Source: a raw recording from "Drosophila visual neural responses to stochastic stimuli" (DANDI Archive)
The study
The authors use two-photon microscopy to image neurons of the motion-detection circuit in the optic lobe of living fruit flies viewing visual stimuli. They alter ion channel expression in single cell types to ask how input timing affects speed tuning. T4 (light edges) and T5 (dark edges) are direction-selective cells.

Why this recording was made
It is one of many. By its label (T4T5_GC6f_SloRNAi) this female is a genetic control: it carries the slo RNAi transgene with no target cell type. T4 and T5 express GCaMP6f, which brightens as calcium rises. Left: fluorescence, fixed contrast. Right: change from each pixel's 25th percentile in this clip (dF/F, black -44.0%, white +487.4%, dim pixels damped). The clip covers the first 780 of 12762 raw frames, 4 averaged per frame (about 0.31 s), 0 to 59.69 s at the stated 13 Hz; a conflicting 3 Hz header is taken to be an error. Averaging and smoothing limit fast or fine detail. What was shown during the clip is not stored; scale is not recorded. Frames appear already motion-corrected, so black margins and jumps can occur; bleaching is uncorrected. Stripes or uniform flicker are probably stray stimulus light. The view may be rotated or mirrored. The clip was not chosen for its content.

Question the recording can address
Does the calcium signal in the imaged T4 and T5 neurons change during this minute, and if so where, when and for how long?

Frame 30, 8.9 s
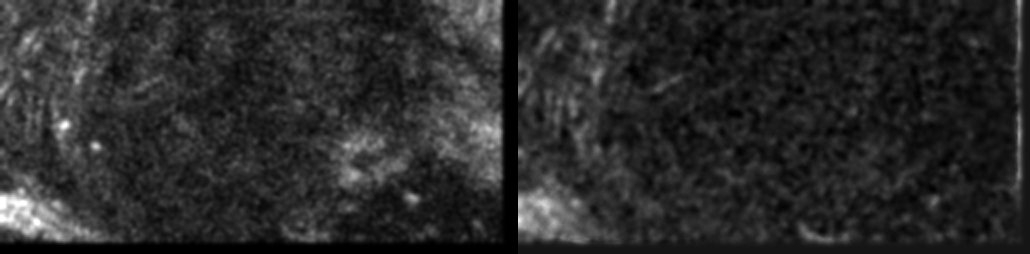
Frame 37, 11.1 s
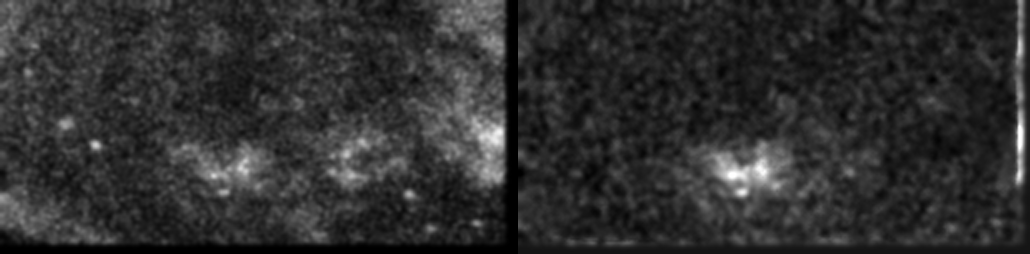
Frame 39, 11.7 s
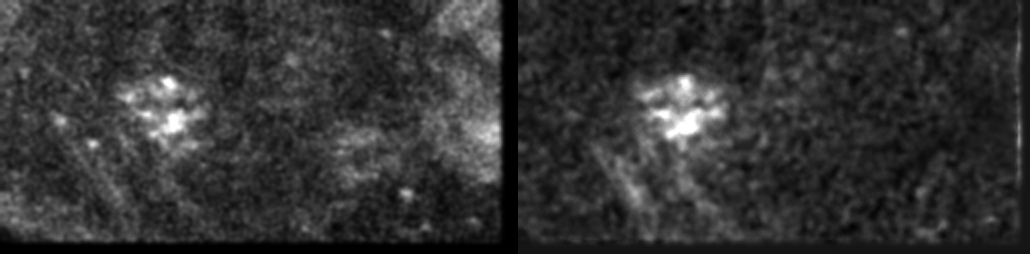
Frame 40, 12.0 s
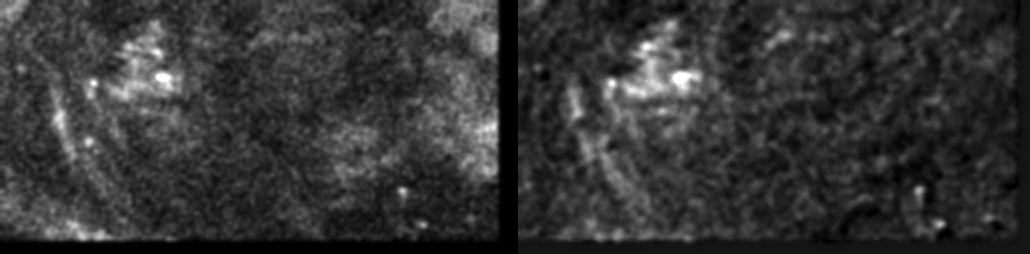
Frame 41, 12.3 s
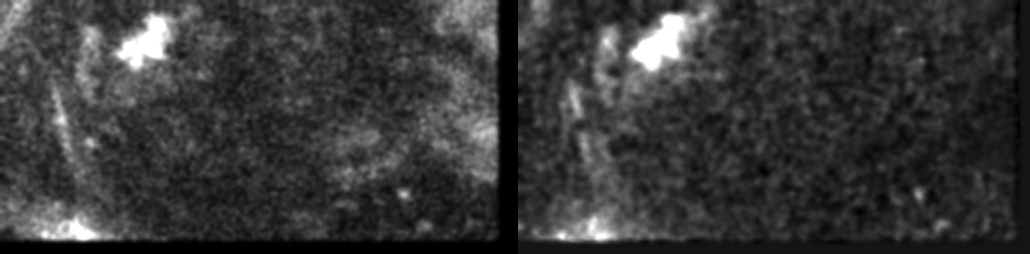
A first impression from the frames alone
The waves fit a hidden 12 s schedule, repeating every 48 s, with order-dependent latency. Seen: wave activity starts at about 10.5, 22.5, 32.3, 44.6 and 58.5 s. Background light rises near 8, 32 and 56 s and falls near 24.5 and 48.5 s. Inference: assumed epoch starts at 8, 20, 32, 44 and 56 s give latencies of about 2.5 s for the forward order (waves 1, 2, 5) and only 0.3-0.6 s for the reversed order (waves 3, 4). An edge sweeping a screen in opposite directions should do this, reaching the imaged receptive fields late one way and early the other. The 11.7 and 59.7 s frames, 48 s apart, show clusters at nearly the same site with a similar oblique strand below. The missing stimulus may therefore be four conditions in turn: light and dark edges, each in two directions. The notes give the order and light changes but not this schedule. The 20 and 44 s starts are fitted, not seen as light changes.

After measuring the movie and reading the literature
Waves follow a shared 12-second visual stimulus schedule
In six fly recordings the background light follows the same roughly 12-second schedule, and in five of them the activity pattern in motion-detecting cells returns after 48 seconds, as expected if light and dark edges swept across a screen in one direction and then the other.

T4 and T5 neurons map visual space in order, so an edge crossing the screen should light them as a travelling patch, and an opposite edge in reverse. The first reader proposed this as the hidden cause of the waves. No stimulus file or Methods could be read and no later cycle was available, so that cause remains inferred; the timing is measured.

In the main movie a bright cluster climbs in waves 1, 2 and 5 and descends in waves 3 and 4. The top of its path peaks 4.6-4.9 s after the assumed start one way and 1.2 s the other. Pixels late in wave 1 are early in wave 3 (rho -0.61, slope -0.90). The same reversal between waves 2 and 4 is visible but not significant (p 0.27).

Across six flies the background light goes up, down, up, down, up in all six, though apparent starts vary by up to 4 s. The last 3.4 s best match the pattern 48.0-48.6 s earlier in five of six flies, out of all lags from 6 to 56 s; this survives removal of uniform and slow light, and quiet-window templates do not prefer 48 s. The 12 s match is less general: waves 1 to 2 in three of six by both methods. Waves 1 and 3 are opposite in sign in six of six, significantly in three; waves 2 and 4 in four of five, significantly in one. One recording, rec_15982497, has a wrong-sign order for waves 3 and 4, and rec_15982834 lacks the 48 s match.

A bottom-left band responds to light increase and little to decrease in four of six, as T4 dendrites would; that identity is inferred.

Averaging four raw frames limits timing to about 0.31 s and could blur order, but cannot create 12 or 48 s intervals. The 25th-percentile baseline lets light steps leak into dF/F; the light-removed test addresses this. The 60 s excerpt allows only one, partial, repeat. Motion correction makes bright margins and puncta halos, not the travelling cluster.

Two corrections: light begins to fall near 20-21 and 44-45 s, so those starts are not only fitted; and the latency rule holds for the path, not for the bottom-left band.

The nearest paper opened, PMC13211874, says its T4/T5 recordings always began with ON and OFF edges in four directions. This is an ordinary stimulus response. What is left as new is the recovered stimulus timing for these clips.

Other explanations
1. Spontaneous or self-propagating waves (about 1%). Against: 48.0-48.6 s repeat in 5 of 6 flies and shared light steps. For: nothing measured.
2. Stray light alone (about 1%). Against: clusters are local, travel and are brief; the 48 s match survives removal of uniform and slow light. For: light and waves share timing, as any stimulus account predicts.
3. Motion, registration or focus artefact (about 1%). For: small jumps, puncta halos and bright right and bottom margins are present; rec_15982497 is affected. Against: the cluster path and its reversal.
4. Another moving pattern with the same light course, such as a wide bar or filling wipe that is equivalent to an edge, or differing directions that are not exactly opposite (about 12%). For: weak 2/4 statistics; slopes from -0.22 to -1.31 for waves 1/3. Not excluded by pixels.
5. Wrong clock: if 3 Hz were right, 12 s becomes about 52 s; order and 1:4 ratio would stand.

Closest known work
Nearest: PMC13211874 (opened). T4/T5 recordings 'always started by showing ON and OFF edges moving into four directions' at 20 deg/s for ROI selection. Same: opening edge probe, both polarities, opposite directions. Differs: different study, pseudorandom order, no 12 s schedule.
PMC5582866 (opened): layer direction selectivity about 0.8 with gratings, and about the same with ON and OFF edges. Same: direction by layer. Differs: no sweep timing in the passages read.
PMC5047565 (opened): T4/T5 direction maps in the lobula plate. Same: regional direction responses. Differs: gratings.
Left as new: only the recovered timing and order of the unstored stimulus in these clips.

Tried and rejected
The first 48 s lag search was limited to about 48.3 s by the clip end, so its maximum lay at the edge of the range; it is replaced by the backward search over 6.2-56 s. Unrestricted peak-latency maps mixed early band, main wave and late responses and gave wrong-sign results in rec_15982183 and rec_15982497. Free search for the mirrored start gave 45.5-46.8 s sums in 4 of 6, but 36.6 and 28.6 s in rec_15982183 and rec_15983098, against. In rec_15982834 the high-pass version gave roll p 0.003 at 48 s, but r is only 0.09 and the best lag is elsewhere, so it is counted as a failure. Full-length autocorrelation could not be run.

